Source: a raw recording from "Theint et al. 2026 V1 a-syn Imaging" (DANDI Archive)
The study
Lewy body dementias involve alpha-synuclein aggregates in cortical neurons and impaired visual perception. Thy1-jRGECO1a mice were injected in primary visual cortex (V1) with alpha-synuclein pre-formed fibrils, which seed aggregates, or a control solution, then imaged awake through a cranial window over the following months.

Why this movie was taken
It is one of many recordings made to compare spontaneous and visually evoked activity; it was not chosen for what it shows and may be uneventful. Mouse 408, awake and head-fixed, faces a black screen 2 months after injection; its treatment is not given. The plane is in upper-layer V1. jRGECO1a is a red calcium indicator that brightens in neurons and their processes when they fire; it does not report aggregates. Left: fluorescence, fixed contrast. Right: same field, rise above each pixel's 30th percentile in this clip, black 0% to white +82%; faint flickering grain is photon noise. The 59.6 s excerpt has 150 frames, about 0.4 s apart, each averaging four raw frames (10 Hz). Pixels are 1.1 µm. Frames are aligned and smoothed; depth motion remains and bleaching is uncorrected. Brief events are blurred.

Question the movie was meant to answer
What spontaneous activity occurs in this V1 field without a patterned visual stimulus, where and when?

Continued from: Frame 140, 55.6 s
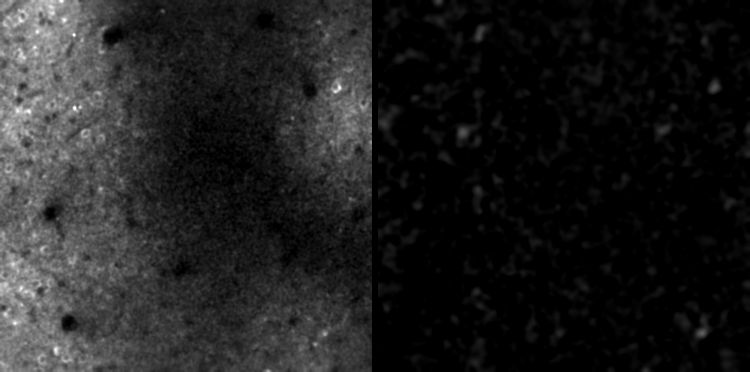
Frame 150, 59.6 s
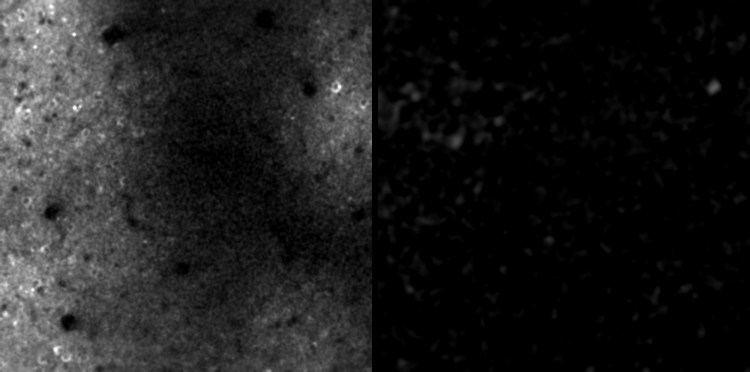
The network closes the clip with another relay of short, cell-specific bursts, then a field-wide fall in signal. The ringed soma in the well-lit tissue, dim at 55.6 s, is intense at 56.4 and 56.8 s, a second burst stronger than the first. Its ring dims to near rest at 57.6 s without leaving the plane, then is moderately raised again at 58.0 to 58.4 s, suggesting a third, smaller bout. The far-side ringed soma, only weakly raised until 56.4 s, bursts at 56.8 s, in the same place as its burst at 33.2 s.

A lower well-lit soma rises at 56.8 s, peaks at 57.6 to 58.0 s and leaves a faint remnant by 58.4 s, while a far-margin cell is active at 58.0 to 58.4 s and one at the lower margin bursts at 58.8 s. The weak neuropil lift from 56.4 to 57.6 s accompanies these staggered bursts, so shared drive is possible but the cells do not peak together.

By 59.6 s signal has fallen about 6% below its usual level across the field, shadow included, as in earlier troughs; waning activity and a brightness change cannot be separated. Overall, spontaneous activity here is sparse and mostly asynchronous, with one distinctly busier spell from 35.2 to 40.0 s that coincided with a displaced plane.

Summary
Upper-layer V1 pyramidal neurons fire without patterned visual input, presumably driven by recurrent and thalamic input and brain state. Spikes admit calcium, jRGECO1a brightens, and the signal decays as calcium is cleared; in other Thy1-jRGECO1a lines it halves in 0.11 to 0.18 s (PMC6181368). Usually two or three somata were active at once, most transients lasted one or two frames, and many cells fired repeatedly. A soma beside the shadow's near edge fired at 35.2 to 37.6, 39.2 to 40.0 and 43.2 to 43.6 s, and more weakly at 0.0, 17.6 and 50.8 s. Other strong events were at 7.2, 8.8, 14.8, 16.0, 25.2, 54.8 and 56.4 s, and two touching cells near the lower margin at 17.6 to 18.8 s. From 35.2 to 40.0 s the network was busiest, with two to three times as many active cells. Neuropil lifts of 5 to 12%, including those at 4.8, 8.8, 18.4, 21.2, 34.8, 38.0, 44.8, 50.4 and 55.2 s, were mostly brief, and similar field-wide swings occur in other recordings made this way.

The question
The movie answers partly. Spontaneous activity here is sparse and staggered; about 60% of clear transients lay in the well-lit third of the field. The clearest evidence is the recurrent shadow-edge soma, the paired burst at 25.2 s and the ringed soma at 54.8 and 56.4 s, all bright in raw fluorescence. Coordination is modest: co-active cells varied somewhat more than shuffled timing predicts, and cell counts rose weakly with field-wide signal. Soma rings show a sustained plane shift from 34.8 to 40.0 s, so the busy spell is partly confounded; counting only cells also seen active at other times, it still had about twice the usual activity. Most other lifts and falls came without unusual structural change, so shared neuropil activity or uniform brightness changes are likelier than depth. Slow dimming over the minute was only about 1%, too little to explain late quiet. The shadow weakens central signals, and spike counts cannot be read. Without running or pupil records, a visual comparison or known treatment, neither cause nor alpha-synuclein effect can be judged.

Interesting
1. The shadow-edge soma stayed active for about 2.4 s, then fired two more strong bouts within six seconds. It may have persistent input or high excitability. I am confident of the recurrence, but not of its cause. Longer recordings with targeted electrophysiology could test it; repeated imaging with an aggregate label could test any link to pathology.

2. Two touching somata fired together at 11.2 and 25.2 s, but the ringed one fired alone at 14.8 s and outlasted its partner at 26.0 s. The two touching cells near the lower margin likewise fired together at 17.6 s and separately at 18.4, 18.8 and 30.4 s. Common input or coupling is possible. Confidence that these are separate cells is good; confidence in a special link is low. Faster imaging and paired recordings would help.

3. The busy spell coincided with the plane shift and the largest neuropil lift, as a movement or arousal bout might produce. In mouse V1, however, running in darkness hardly changed layer 2/3 excitatory activity (PMC5030095), so running alone need not explain it. Confidence is low. A static second fluorophore, volumetric imaging and simultaneous pupil and running measurements could separate movement from state-dependent input.

